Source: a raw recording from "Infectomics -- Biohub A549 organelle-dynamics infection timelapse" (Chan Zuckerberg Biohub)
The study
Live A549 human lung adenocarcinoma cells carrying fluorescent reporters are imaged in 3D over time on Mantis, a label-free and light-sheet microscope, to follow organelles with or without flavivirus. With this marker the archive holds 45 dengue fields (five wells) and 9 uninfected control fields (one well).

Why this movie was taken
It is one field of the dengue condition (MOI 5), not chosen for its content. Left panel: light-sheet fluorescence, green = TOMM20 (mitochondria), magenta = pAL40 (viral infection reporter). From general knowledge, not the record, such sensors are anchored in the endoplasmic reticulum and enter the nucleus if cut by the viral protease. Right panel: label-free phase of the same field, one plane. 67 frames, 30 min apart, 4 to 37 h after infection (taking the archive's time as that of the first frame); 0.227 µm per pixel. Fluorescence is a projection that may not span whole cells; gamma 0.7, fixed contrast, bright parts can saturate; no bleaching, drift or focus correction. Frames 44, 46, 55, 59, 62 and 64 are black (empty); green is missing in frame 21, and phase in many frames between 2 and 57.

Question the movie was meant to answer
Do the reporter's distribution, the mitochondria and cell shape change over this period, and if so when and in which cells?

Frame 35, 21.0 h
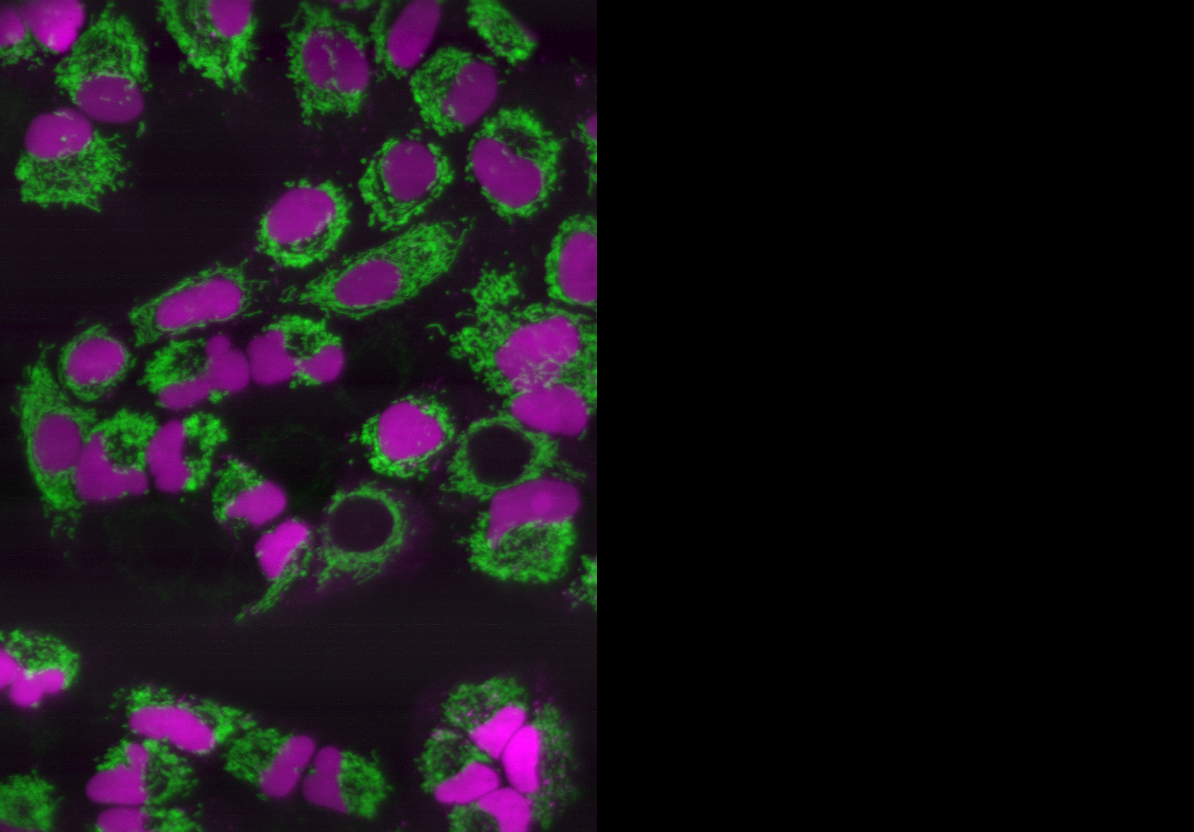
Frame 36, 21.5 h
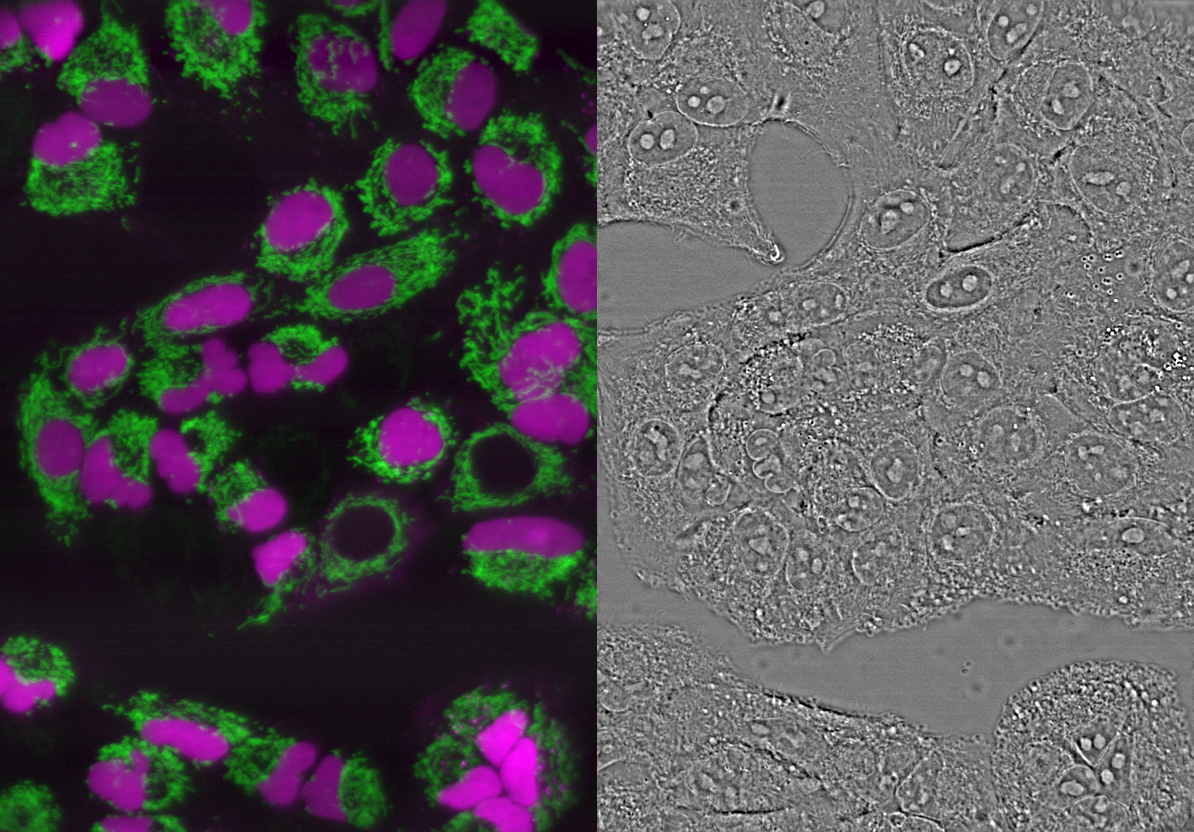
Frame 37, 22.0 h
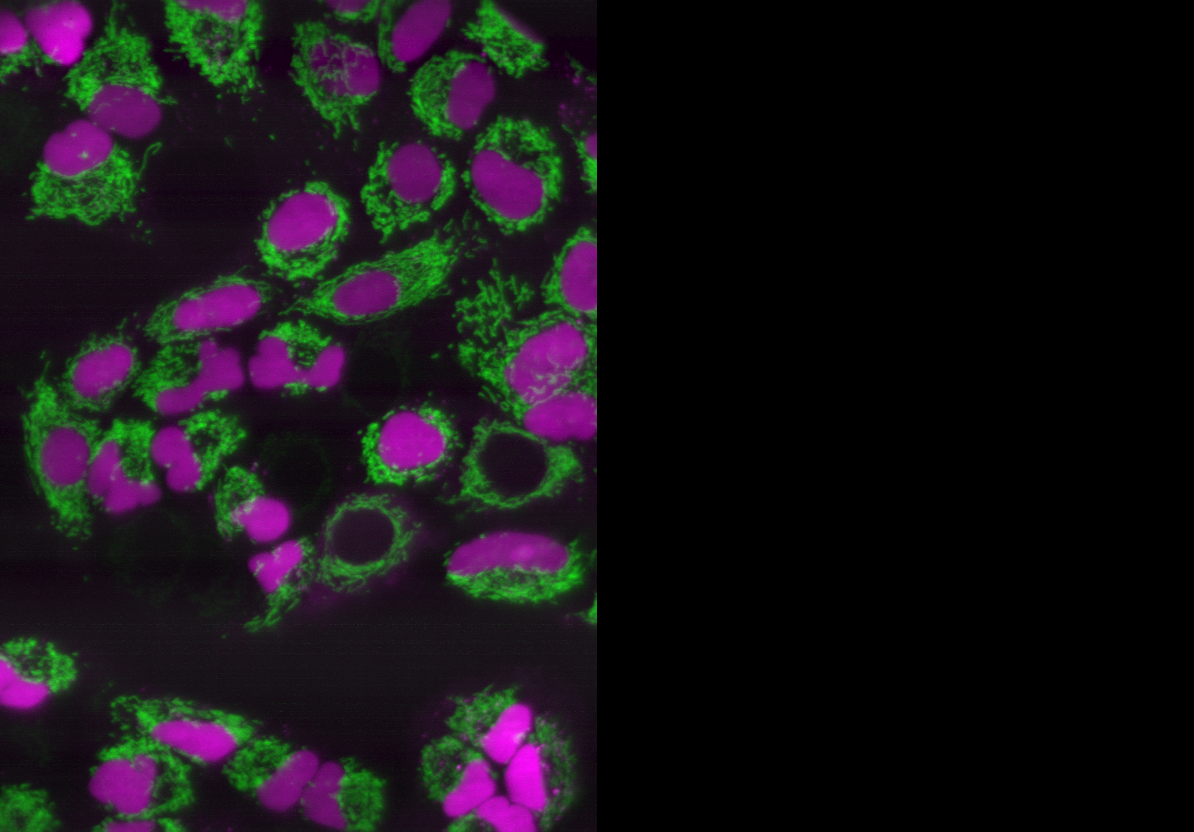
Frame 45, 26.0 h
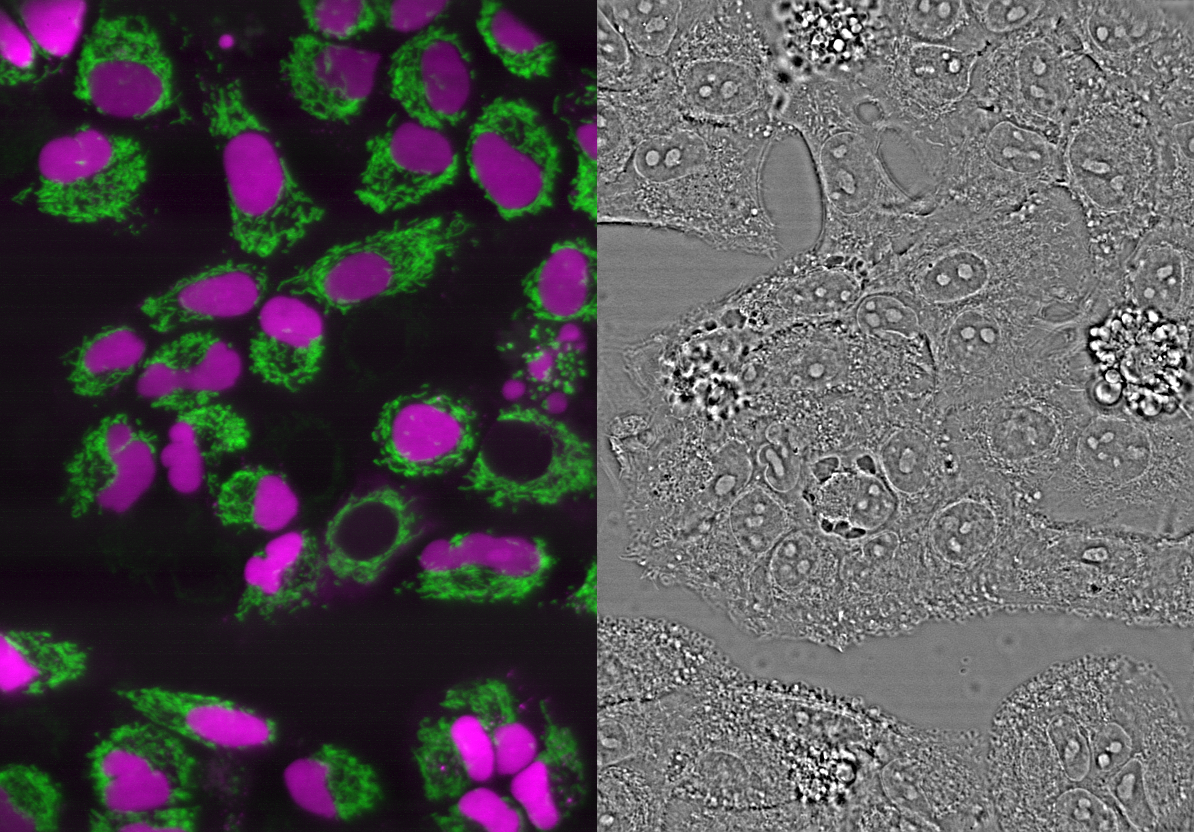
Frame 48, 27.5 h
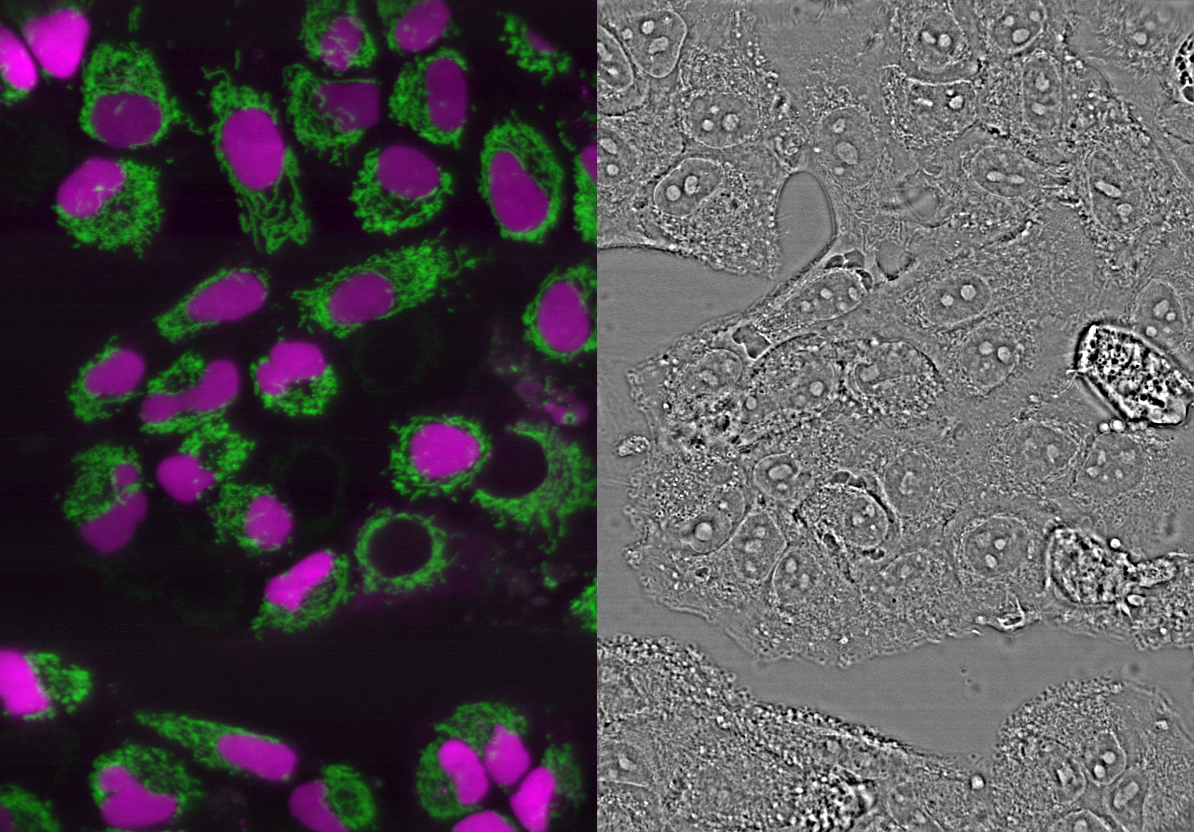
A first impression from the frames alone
An interphase nucleus closes into an apparent ring around a mitochondrial cluster, then becomes compact again. At 22 h this pAL40-filled nucleus is a U with TOMM20 tubules in its hollow. At 22.5 to 23.5 h the arms curl around the tubules. At 23.5 and 24.5 h a small mitochondria-containing hole appears enclosed by nuclear signal, and by 26 h the nucleus is compact with its mitochondria on one side. Ring-shaped nuclei are known from other cells, often as a product of abnormal mitotic exit. Here the shape forms hours after division, without rounding, and resolves. A projection cannot tell a true hole from a deep fold. Guess: a centrosome and its microtubules pull a soft nucleus around themselves; a nuclear lamina weakened by infection would be another cause.

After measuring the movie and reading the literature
A nucleus curls around mitochondria, then compacts again
In one cell of a dengue-treated culture, a nucleus that was not dividing stretched into a dumbbell, curled until its ends appeared to meet around a patch of mitochondria, and was compact again about two and a half hours later; the images cannot show whether the ends truly joined, or why it happened.

Limits first. This is one nucleus. The tests that would settle it, a z-stack for the topology and labels for centrosome, lamina and viral compartment, cannot be run here, and control nuclei are not filled by the reporter, so controls cannot be counted. All tool calls are used.

What is seen. A cell divides at about 15.5 h (frames 23-25). Its right-hand daughter nucleus is whole at 16.5 h beside a round mitochondrial cluster. It pushes a lobe past this cluster from 17.5 h, becomes a dumbbell and then a U by 22 h, and curls into a C after separating from its sister. At 23.5 h nuclear signal encloses a TOMM20-bright patch. The hole shrinks from about 24 to 1.6 µm2 by 25 h and is gone at 26 h. There is no rounding. The sister became bilobed but did not close.

Is it a ring? At 23.5 h the hole holds 3-4% of nuclear signal, so it is open through the projected depth. Whether the arms joined is unknown. A threshold test found the rim weakest at 52-70% of nuclear level, but at its thin lower band, not where the arms meet, so it does not show a seam as I first wrote. A dark line between lobe and body, by eye, and the open C half an hour before favour touching or overlapping arms. The projection could itself produce the closing, by tilt: mitochondria change sides, area falls and the hole floor rises to about a third of nuclear level. Total signal dips 12% and ends 16% up, so folding with unchanged content is only approximate.

Does it repeat? One of four dengue movies showed it, but only about 27 of 107 scan hits in the other three were inspected. One A4 nucleus has a lasting hole that probably follows failed mitosis, the usual reading of toroidal nuclei. In two uninfected movies from one well I saw no ring, but some notched nuclei with mitochondria in the hollow, which weakens any claim for dengue.

Cause is untested. The nearest paper opened, PMC8699624, shows flavivirus compartments at the centrosome with the nucleus bent beside them, dengue-2 forming similar ones, but mature only at 48 h. PMC13288479 adds mitochondria condensed at such sites in A549 with other viruses. An ordinary Golgi-centrosome centre in a crowded, newly divided cell would serve as well.

Verdict. A real, well-resolved sequence in one cell, an extreme case of known nuclear indentation; neither ring topology nor a role for infection is shown.

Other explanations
1. True joined ring: 15%. For: hole at cytoplasmic level at frame 40, and the weakest rim is not at the arm contact. Against: open C half an hour earlier, dark line by eye at frames 41-43. Not decided; needs the z-stack.
2. Tilt or overlap of a U-shaped nucleus gives the closing in projection: 30%, compatible with the favoured account. For: side switch of mitochondria, smaller area, rising hole floor. Against: the dumbbell-to-C change is large and in plane.
3. Crowding: contributes 25%. For: sisters press together until frame 37 and the curl follows their separation. Not measured.
4. Abnormal mitotic exit: 5%. Two daughters; whole nucleus at frame 26; ring about 7 h later. Fits the A4 nucleus better.
5. Lamina weakened by infection: untested.
6. Frame, drift or noise artefact: under 3%; consecutive frames, no saturation.

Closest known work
PMC8699624 (opened), the nearest: ZIKV toroidal viroplasm organised by the centrosome, nucleus bent into a concave bean shape beside it; DENV-2 forms similar toroids, mature at 48 h. Differs: SNB19 cells; the passages read describe no nucleus closing around mitochondria and reopening or compacting.
PMC13288479 (opened): A549, WNV and ZIKV vesicles clustered at the MTOC in a vimentin cage with condensed mitochondria. Differs: other viruses; no curling nucleus in the passages read.
PMC10822581 (opened): toroidal nuclei with a void enclosing cytosolic components, as a chromosome-instability marker. Same appearance; differs in the proposed origin. Its source PMC8032240 could not be opened.
PMC516025 and PMC4350100 (not opened; abstracts): cytoskeleton and HL-60 nuclear lobulation; lobulation from faulty reassembly at telophase.
Left as new: the time course of one reversible near-closure, nothing about cause.

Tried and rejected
Tracking in a check jumped to the sister at frame 35; those values are not used. In a check frames 26-36 and 47 merge neighbours at some thresholds; not used. Scan 1 found only frame 43 of the known case; scan 2 found 40-42, with many false hits. Low-solidity counts are of nucleus-frames with touching sisters merged; not used. The threshold test of the arm contact landed on the lower rim, so it does not test the contact. Matching counts in controls could not be made.

